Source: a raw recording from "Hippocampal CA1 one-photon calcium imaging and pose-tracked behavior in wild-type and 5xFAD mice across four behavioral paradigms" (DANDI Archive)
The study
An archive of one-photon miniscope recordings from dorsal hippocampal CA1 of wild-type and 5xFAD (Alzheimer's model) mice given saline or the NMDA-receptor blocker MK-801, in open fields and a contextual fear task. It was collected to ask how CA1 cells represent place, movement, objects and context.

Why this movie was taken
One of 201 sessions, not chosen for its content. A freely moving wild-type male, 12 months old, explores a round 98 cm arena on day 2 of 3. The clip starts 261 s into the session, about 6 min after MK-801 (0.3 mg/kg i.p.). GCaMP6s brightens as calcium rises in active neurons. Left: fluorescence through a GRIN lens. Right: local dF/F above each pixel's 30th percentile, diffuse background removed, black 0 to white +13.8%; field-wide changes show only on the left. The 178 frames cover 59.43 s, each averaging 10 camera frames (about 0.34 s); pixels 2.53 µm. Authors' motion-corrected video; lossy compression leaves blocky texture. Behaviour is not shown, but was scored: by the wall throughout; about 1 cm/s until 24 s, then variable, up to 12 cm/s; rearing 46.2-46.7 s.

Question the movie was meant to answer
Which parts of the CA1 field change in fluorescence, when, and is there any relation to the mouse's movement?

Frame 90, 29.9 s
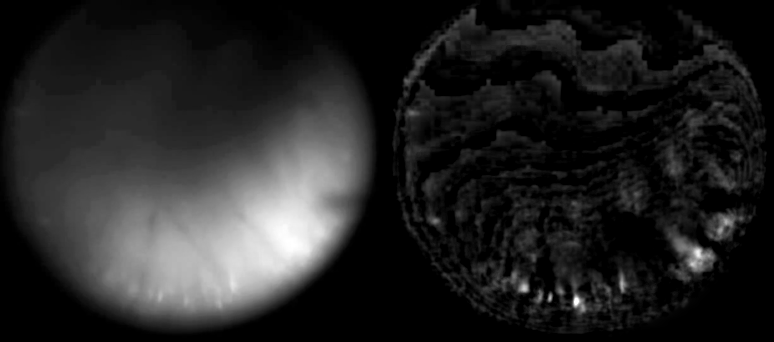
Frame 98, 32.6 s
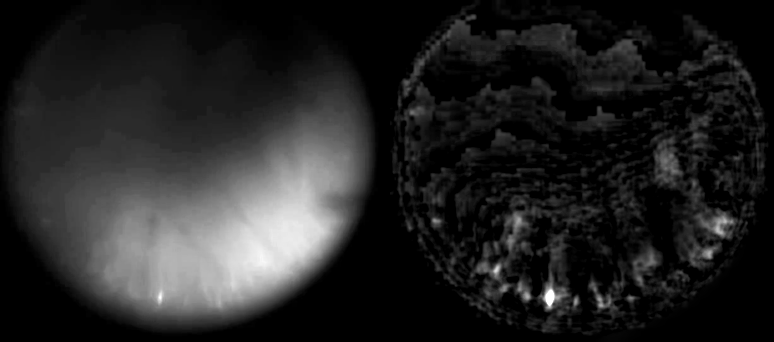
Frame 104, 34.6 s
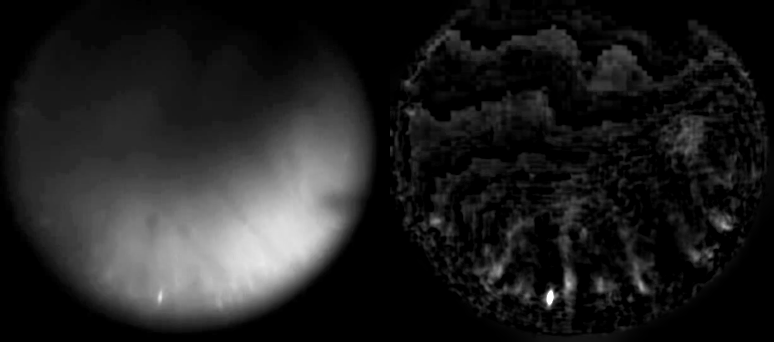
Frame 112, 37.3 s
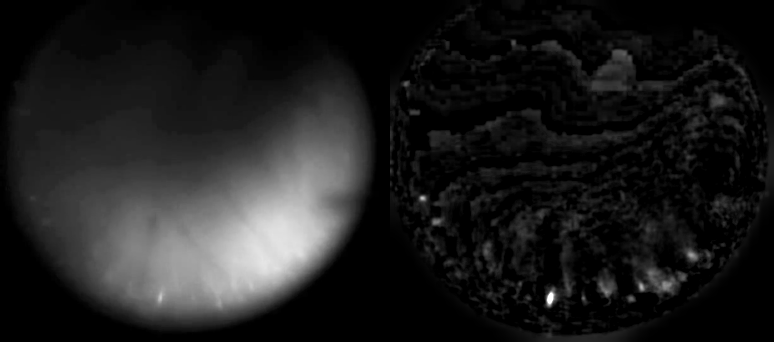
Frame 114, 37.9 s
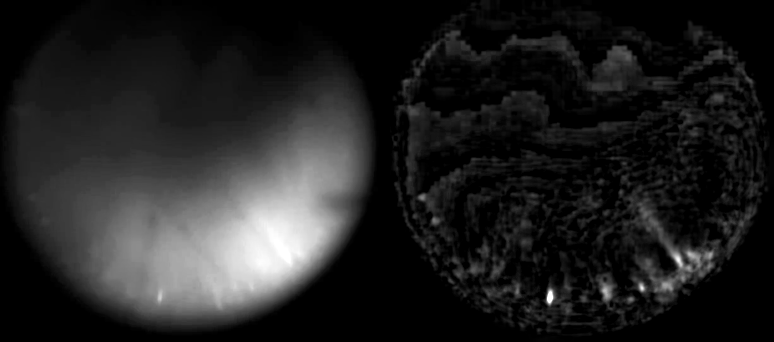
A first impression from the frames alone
The same site fades in 2-3 s after one event and takes about 15 s after the next. Seen: the neuron that dominates from 30.6-30.9 s lies, within a few µm, at the site of one of the two adjacent cells lit at 26.9 s, which was dim by 29.9 s. The second event falls only to half by about 39 s and reaches near rest by 47 s. Established: GCaMP6s fades over a second or more after a brief burst, and longer at high calcium load. Inference: if this is one cell, slow clearance cannot be its fixed property. Prolonged, tapering firing or load-dependent clearance (buffer or extrusion saturation) becomes likelier. The notes treat the slow fade without this within-site comparison. Slow decays also occur without MK-801, so the drug is not implied.

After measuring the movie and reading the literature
One cell's small flash fades faster than its large
A hippocampal cell that flashed twice seemed to fade much faster the first time, but that fade was only half done when a second, three-times-larger flash began, so the difference is about twofold, rests on one pair of events and is not clearly beyond measurement error.

First, what is missing: full-rate source extraction, all of this cell's events in the session, and electrophysiology were not available, so firing and calcium clearance are untested. What follows concerns one cell and one pair of events.

The site identity holds. The two events lie 0.4 px, about 1 µm, apart with equal horizontal widths, negligible motion and no repeated frames. The neighbour is a separate spot about 10 px away. Cells stacked in depth cannot be excluded.

The contrast is overstated. I measured the left panel because the right is clipped through most of event 2. Event 1 peaks at 32 units and still holds half its peak when event 2 begins. It never returned to rest. Its apparent time constant is 4.4-5.7 s; event 2, three times larger, halves in about 7 s with tau 8.8 s. The ratio is about two.

That twofold difference is fragile. In 15 combinations of aperture and background, event 2 is slower in 13, but by 1.5-fold or more in only 8, and background taken below the cell nearly removes it. A synthetic 8.8 s event at the same site read as 4.7 s or less in 4 of 60 overlapping windows. At matched brightness the fall from 24 to 16 units takes 1.7 and 2.4 s; only the step from 32 to 24 differs strongly, 0.7 against 4.0 s.

Several results go against the simplest account, slower decay with larger load. The half of the cell away from its neighbour fades even faster in event 1, so neighbour light is not the cause. The neighbour itself shows 9.0 and 3.4 s decays at similar peaks, and another cell's larger event is not slower. In the main movie bigger events are slower in 1 of 8 pairs, and across six movies in 3 of 6 strictly isolated pairs. In favour, pooled events in all five other movies show a weak positive relation (rho 0.18-0.44). The saline animal is included, so the drug is not implied.

I still favour an ordinary account at about 60%: two unequal bursts, the first truncated and measurement-limited, the second slow because of greater load or longer firing. Tapering firing as the main cause is the leading rival; the smooth fade argues against it, sustained plateaus in another cell for it. A distinct clearance state is unlikely but not excluded.

Neither the record nor any paper found reports this pair. Use-dependent slowing of GCaMP decay, 1.5-3-fold in slice boutons, is in print (PMC12045362). What remains new is at most one uncontrolled in vivo example. The reader's logic, that slow decay need not be a fixed cell property, is sound, but this pair adds little to it.

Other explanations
(1) Prolonged or tapering firing in event 2. For: early tau 11.6 s, later about 8.6 s; the mouse was still running at 30-34 s (12 then 9 cm/s); another cell (219,302) stays on a plateau at 43-46 s, so sustained activity occurs here, and tau does not track peak. Against: nearly exponential fade (residual sd 2.1 on about 99), and two of three upward steps (37.6, 43.0 s) coincide with field-wide brightening, leaving one small step at 48.0 s. About 23%.
(2) Local background or neuropil change shared by the window 26.9-30.2 s. For: two adjacent cells both fade fast in those frames, and background placement changes tau1 from 3 to 10 s. Against: blank sites change by only 0.2 units on median (sd 4.4). I count it as part of the main account.
(3) A change of clearance state beyond ordinary load dependence. For: 32 to 24 units takes 0.7 vs 4.0 s, and the neighbour's two unequal decays. Against: 24 to 16 takes 1.7 vs 2.4 s; background sensitivity. About 8%.
(4) Two overlapping neurons. Against: 0.4 px, equal horizontal width; cells stacked in depth cannot be excluded. About 5%.
(5) Lateral motion or repeated frames: excluded. Axial focus change: not independently tested. About 4% for focus.
(6) MK-801: not supported; slow decays also occur with saline.

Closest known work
Nearest: PMC12045362 (passages opened). Fluorescence decay slows with spike number (GCaMP6f 78 to 130 ms, jGCaMP8f 41 to 123 ms, 1 vs 10 pulses); it cites indicator saturation and buffering as classic causes. Same: larger load, slower decay in one structure. Differs: granule-cell boutons in slice, not GCaMP6s, milliseconds rather than seconds. Left as new: at most one uncontrolled in vivo CA1 example with unknown spikes.
PMC8060029 (passages opened): spikes plus GCaMP6s in cortex; decay constants for 1-5 spike events and trial-to-trial amplitude variability.
PMC12483510 (passages opened): large, prolonged CA1 somatic transients interpreted as complex spike bursts; no decay comparison in the passages read.
PMC8775446 (passages opened): CA1 miniscope events fitted with a free decay time.
PMC5138832 (abstract in search only): high-affinity GCaMPs distort transient time course.

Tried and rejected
Right panel for decays: rejected, it clips at 255 until about 38 s. My earlier idea that the neighbour's light made event 1 look fast: contradicted, since the half away from the neighbour is faster still. Simple amplitude-tau scaling: weak across pooled events in the other movies, absent in the main one and 3 of 6 in strict pairs. Small inflections as evidence of tapering firing: two of three follow field brightening. Counterexample cell (232,285): peaks about 26 and 41 on the trace, tau 8.4 s and 5.4-6.7 s, i.e. bigger not slower. Needed but not possible here: full-rate CNMF-E, all events in the session, electrophysiology.
Could processing have produced it? The right panel's baseline subtraction and clipping exaggerate the contrast. Averaging 10 frames (0.34 s) cannot create tau of 4 vs 9 s but hides brief spikes. One-photon haze and lossy compression can alter small event 1 more than large event 2. The 59 s excerpt leaves only two events at this site.

